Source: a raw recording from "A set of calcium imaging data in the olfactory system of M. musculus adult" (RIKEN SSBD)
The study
In vivo two-photon GCaMP imaging of the adult mouse olfactory system (sensory neuron cell bodies, their axon terminals in glomeruli, mitral/tufted cell dendrites and cell bodies), comparing activity during nasal airflow and during odors at several dilutions.

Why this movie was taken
It is one of a series of recordings of an increase in nasal airflow (rates unknown), not chosen for what it shows. The field is olfactory bulb glomeruli; the labelled elements are inferred to be mitral/tufted cell dendrites. GCaMP variant and genotype are not given. Artificial sniffing is inferred, one 0.6 s cycle. Stimulus times are not recorded; onset at about 43 s is inferred from signal timing in sampled trials of the series. Both panels show the same 493 x 24 µm strip (0.66 µm per pixel, enlarged 3x). Top: fluorescence, gray, fixed contrast. Bottom: dF/F against the mean of 36-41 s, blurred 4 µm: black no change, red to yellow to white increase, blue to cyan decrease. Frames are 0.105 s apart, each the mean of 3 scans, covering 36.0-63.8 s of a 70 s recording. No motion or bleaching correction; detector offset not subtracted.

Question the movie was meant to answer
Does GCaMP fluorescence in the glomeruli change when nasal airflow is increased, and if so when, where and in which direction?

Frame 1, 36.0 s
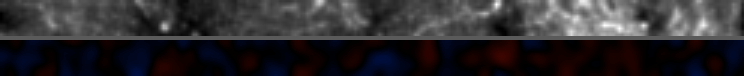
The strip crosses several olfactory bulb glomeruli, the neuropil balls where axons of sensory neurons sharing one odorant receptor excite the dendritic tufts of mitral and tufted cells, under the control of local periglomerular and short-axon interneurons. The GCaMP is probably in the mitral/tufted dendrites, which fits the thin, bright, branching processes woven through the hazy neuropil; the darker gaps are probably glomerular borders or vessels. When a tuft is depolarised, calcium enters through voltage-gated channels and NMDA receptors and GCaMP brightens, over tens to hundreds of milliseconds; inhibition can dim it by cutting ongoing firing. Other work shows that many olfactory sensory neurons respond to the mechanical force of airflow as well as to odor, so stronger flow through the nose could drive glomeruli without any added odorant, or recruit inhibition that suppresses some of them. The experiment tests this by raising flow, probably near 43 s.

For now the circuit sits at baseline. Weak rises and falls are scattered in small patches that do not fill whole glomeruli, as expected from noise plus perhaps some spontaneous or sniff-locked activity. One stretch of neuropil is much brighter at rest, but expression level and depth could explain that as well as higher resting calcium.

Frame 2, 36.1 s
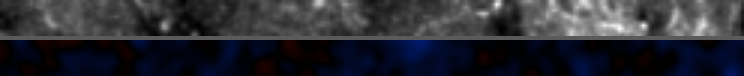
The glomeruli are still at baseline, with no sign of a lasting response. Fluorescence is 2-3% lower than 0.1 s earlier in the brightest neuropil, the processes beyond it and the dim neuropil on its other side, while the far, dim half changes by about 1% or less. The few weak rises are again small patches that fill no glomerulus, and the dendritic branches look the same in the resting image.

Glomeruli serving different receptors would not be expected to share such a faint, fast dip through local inhibition alone. A common sensory rhythm could produce it: between two artificial sniffs, axon terminals release less glutamate and the tufts lose a little calcium, and a 0.6 s cycle would span about six frames. A uniform fluctuation in detected light fits poorly, because it should dim the far half equally. A slight shift in focal depth with breathing or pulse remains possible, and two frames cannot show a rhythm. A dip this weak sets the background that any flow-driven suppression must exceed, in size and duration, to count as real.

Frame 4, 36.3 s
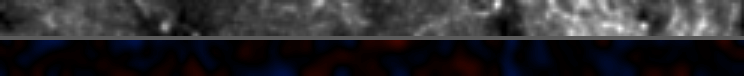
The glomeruli remain at rest, and the faint dip has mostly gone. Fluorescence was still slightly low across the middle and the brightest neuropil about 0.1 s ago, but the strip now shows only a mix of weak rises and falls around its baseline mean. The rises lie in the dimmer neuropil beside the brightest stretch, yet they fill no glomerulus and are no larger than the earlier flicker.

A dip that reverses within about 0.2 s argues against sustained inhibition of the mitral/tufted tufts, which should hold calcium down for longer. A return of weak excitatory drive within the 0.6 s artificial sniff cycle could explain the recovery, and so could small movement in depth; the drive would have to recur at that period, in the same glomeruli, to be convincing.

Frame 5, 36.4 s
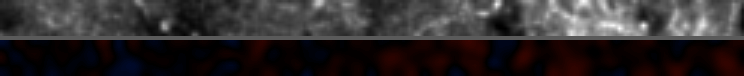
The glomeruli are still at baseline, but the weak fluctuation has swung upward: the brightest neuropil, near its mean 0.1 s ago, now sits 1-2% above it, together with the dimmer neuropil beside it. The far, dim end of the strip stays mixed, with a few faint dips. The rise is patchy, no stronger than earlier flicker, and leaves the resting pattern of dendrites unchanged, so it is not a response to flow.

The same region was slightly low about 0.3 s ago, roughly half an artificial sniff cycle. Sensory axons weakly exciting mitral/tufted tufts on each sniff could produce such a swing, and only glomeruli receiving that drive would show it. A change in detected light should have lifted the far end too, so it is less likely; small movement in depth is not excluded. Repetition at about 0.6 s in the same glomeruli would favour sniff-locked calcium.

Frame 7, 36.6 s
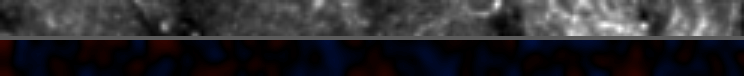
The glomeruli are still at baseline, and the weak upswing of 0.2 s ago has not grown into a response. The dim neuropil beside the brightest stretch held a faint rise for about another 0.1 s, then slipped slightly below its mean. The brightest neuropil is now mixed, with faint dips and a few small rises. Neither change fills a glomerulus, and the resting dendritic branches look the same.

The signal is falling again about 0.5 s after the earlier dip, close to the 0.6 s inferred for a sniff. Crossing below the mean does not argue against calcium: the baseline is averaged over many sniffs, so a sniff-locked calcium signal in mitral/tufted tufts must lie above it near each peak and below it between peaks. One near-match cannot establish sniff-locked drive, though; several more cycles in the same glomeruli would be needed.

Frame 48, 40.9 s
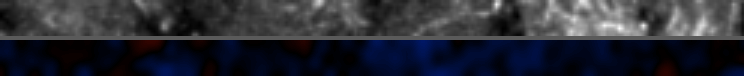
The mitral/tufted tufts are still at rest, probably before the flow increase, but they are beating with the sniff. Over the past 4.3 s no glomerulus has gained or lost calcium lastingly. The fluorescence of the brightest neuropil, the processes beyond it and the dim neuropil beside it rises and falls in step every 0.60 s, by about 2-2.5% either side of the mean; the latest cycle was low at 40.3-40.4 s, high at 40.6-40.7 s and mostly low again by 40.9 s.

This matches the inferred artificial sniff. The dim neighbour swings as one zone some 80 µm wide between dark borders, about the size of a glomerulus, whereas the far, dim half, similarly bright at rest, barely swings. A detection fluctuation would not respect such borders, and in-plane sway is far too small to account for it. Sensory axons therefore probably excite these tufts on each sniff; movement in depth remains possible. In other work, two-thirds of tufted cells and under a fifth of mitral cells showed sniff-locked calcium without odor in anesthetized mice [PMC7378796].

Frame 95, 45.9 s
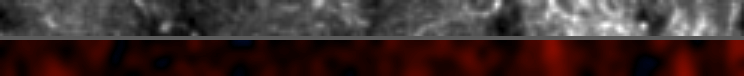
The mitral/tufted tufts have responded, probably to stronger airflow. After more than 2 s of unchanged sniff-paced swings, calcium signal jumps at about 43.5 s across the whole strip at once and peaks within 0.3 s, at 43.7 s: about 15-22% above baseline in the dim neuropil beside the brightest stretch, the brightest neuropil, its edge band and the processes beyond, all of which fill evenly, but only 6-11% in the far, dim half. It then falls quickly. By 45.3-45.9 s half or less remains in most places and about 12% in the edge band, and everything still swings with the sniff; the processes, for instance, drop from 11% at 45.4-45.6 s to 5% at 45.8 s.

A near-synchronous jump across several glomeruli fits airflow-sensitive sensory axons all releasing more glutamate from the first strong sniffs, with unequal sensitivity setting the size. The rapid partial decline suggests adaptation of that input or recruited inhibition. Tissue does not shift measurably in plane at the jump, so lateral displacement is an unlikely cause, though a depth change is not excluded. The link to flow is inferred from timing. No suppression is evident.

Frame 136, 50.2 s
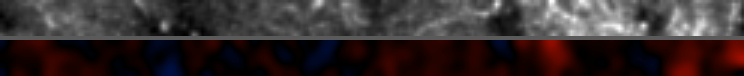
The mitral/tufted response has kept shrinking, unevenly. Averaged over a sniff, the gain since 45.9 s has fallen from about 6% to 2% in the dim neuropil beside the brightest stretch and in the brightest neuropil itself, and from 2-4% to about 1% or less in the far, dim half. The processes beyond the second dark gap keep about 7%, and the band at the edge of the brightest neuropil about 9%. The sniff-paced swing rides on top almost unchanged in these brighter zones, highest at 49.6-49.8 s, lowest at 49.9-50.1 s and returning by 50.2 s.

Sensory axons probably still drive these tufts on each sniff, while the sustained part wanes. In other work, weaker glomerular responses after 30 s of odor came mainly from adaptation of the sensory neurons, not from the synapse [PMC4585128]; the same may apply to airflow, with presynaptic inhibition as an alternative. The edge band is centred on a bright dendrite and is raised even at each minimum, so it may be a process with slowly adapting input. Dips near one dim gap are too local to show suppression of a glomerulus.

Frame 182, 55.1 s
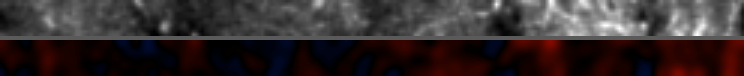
The mitral/tufted response has settled into a plateau, now mostly confined to the processes beyond the second dark gap and the edge band of the brightest neuropil, which stay above baseline through a whole sniff-length cycle. The fast decline stopped near 50.5 s, and a small, brief rebound at about 51-52 s lifted all zones by 1-3%. Since then the processes have averaged about 4-7% and the band 7-9%. In the latest cycle the processes peak at 54.5 s, fall within about 0.2 s and recover only slightly by 55.1 s. The rest of the brightest neuropil and the dim neuropil beside it still rise at 54.5 s but dip below baseline at 54.7-54.8 s, so their average has drifted back close to rest while their sniff-paced swing continues.

Sensory axons may still drive all these tufts on each sniff, with adaptation or local inhibition removing the maintained part in some. Lasting calcium is the likelier cause of the raised processes and band: both rose abruptly with the rest at 43.5 s, which slow focal drift would not do, although drift or bleaching could blur the present level. A small patch at the far, dim end also stays weakly raised. The brief dips do not show glomerular suppression.

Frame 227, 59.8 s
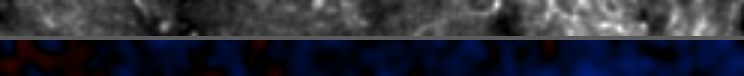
The mitral/tufted tufts have lost their airflow-associated gain, in one quick step. The plateau held until about 55.7 s; by 56.6 s the edge band had dropped from about 10% to near zero and the processes beyond the second dark gap from about 6% to 3% below baseline, with smaller falls everywhere else. From 59.2 to 59.8 s the edge band lies close to or slightly below its pre-stimulus level, the brightest neuropil about 6% below, the processes 5%, the dim neuropil beside it 4% and the far, dim half about 2%. The swing is reduced by about half in the processes, but continues in the dim neighbour, which dips most at 59.5-59.6 s.

So abrupt and shared a fall fits the end of the stronger flow better than continued adaptation: sensory axons suddenly release less glutamate. Where the average had already drifted back to rest, the step carries the tufts below it, so a maintained excitation had probably been masked by a slow loss. That loss could be bleaching, lasting sensory adaptation or lingering inhibition by interneurons. The slight drift before the stimulus, if continued, would explain most of the loss in the far half but only about half of it in the brightest neuropil, so true suppression is possible but unproven.

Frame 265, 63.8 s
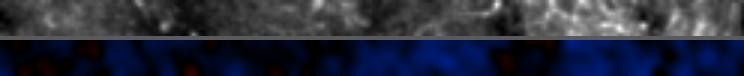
The mitral/tufted tufts have not returned to their pre-stimulus level. The undershoot eased a little near 61 s, by about 1-2% in most zones, then deepened again; over the last sniff-length cycles it averages about 6-7% in the brightest neuropil, 6% in the processes beyond it, 5% in the adjoining dim neuropil and 2-3% in the far, dim half. The edge band lies within about 1% of its old level. The first three regions still swing together, low at 63.2-63.3 s, closer to baseline at 63.4-63.5 s and low again by 63.7-63.8 s, so sniff-paced drive probably continues around a lower mean.

Calcium left from the airflow response should have cleared by now, and the resting dendritic pattern is unchanged apart from a sub-micrometre drift. Adapted sensory axons or prolonged interneuron inhibition could hold the tufts low. Slow bleaching probably contributes, but it cannot produce the partial recovery near 61 s and should not spare the bright edge band. Overall, the airflow-associated change is a fast, widespread rise that adapts within seconds, stays longest in a few processes and ends abruptly; true suppression afterward remains unproven.

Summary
In olfactory bulb glomeruli, sensory axons excite mitral/tufted dendrites while local interneurons restrain them; the imaged processes are probably those dendrites. In other work, some sensory neurons respond to airflow as well as odor. From 36 to 43 s the tufts stay at rest on average, but several glomerular zones swing by about 2-2.5% every 0.60 s, in step with the inferred sniff, while the far, dim half barely does. At about 43.5 s the signal jumps everywhere within 0.3 s, peaking at 43.7 s at 15-22% in the brighter half and its dim neighbour and 6-11% in the far half. It falls by about half or more in most places within 2 s, then more slowly to a plateau by about 50.5 s, with a small rebound at 51-52 s. The plateau is clearest in the processes beyond the second dark gap (about 4-7%) and in a band at the edge of the brightest neuropil (7-10%). Between about 55.7 and 56.6 s every zone steps down. Most then sit 2-7% below baseline until 63.8 s, still swinging with the sniff.

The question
Yes, with the link to flow inferred from timing. GCaMP fluorescence increases across the whole strip at about 43.5 s, evenly through several glomerulus-sized zones but to different heights, adapts within seconds and ends in a step near 56 s, about 12.5 s later. Tissue shows no measurable in-plane jump at either step, and the in-plane sway is too small to make the signal, so calcium is probable; movement in depth is not excluded. Percentages are probably underestimates, because the detector offset was not subtracted. The direction is upward during the stimulus. The later decrease may be partly bleaching, so suppression is unproven. Stimulus times are unrecorded, and this is one trial without a no-stimulus control.

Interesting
1. All zones peak together but adapt unequally: the edge band keeps about half of its peak to the end, while the brightest neuropil beside it returns nearly to rest. The band is centred on a bright dendrite and may belong to a cell or glomerulus with slowly adapting airflow input. My confidence is moderate for the difference and low for its cause. Repeats with a calcium-insensitive red fluorophore and imaging of sensory axon terminals would test it.

2. The 0.60 s swing runs before, during and after the response, and it changes little in size while the mean signal rises by several percent. Stronger flow thus seems mainly to add a sustained drive to the sniff-locked one. It is confined to certain glomerular zones, although dim zones elsewhere are equally bright at rest. My confidence is high for the rhythm and moderate for a calcium origin, since sniff-locked calcium is common in tufted cells without odor [PMC7378796]. Changing or stopping the artificial sniff, while recording nasal pressure, would test it.

3. The step down near 56 s takes zones that had drifted back to rest below it, so maintained excitation was probably masked by a slow loss. The undershoot eases briefly near 61 s and largely spares the edge band, which bleaching alone would not do. Sensory adaptation or lasting inhibition could explain it. My confidence is low. No-stimulus trials, longer recordings and local GABA receptor blockade would help.

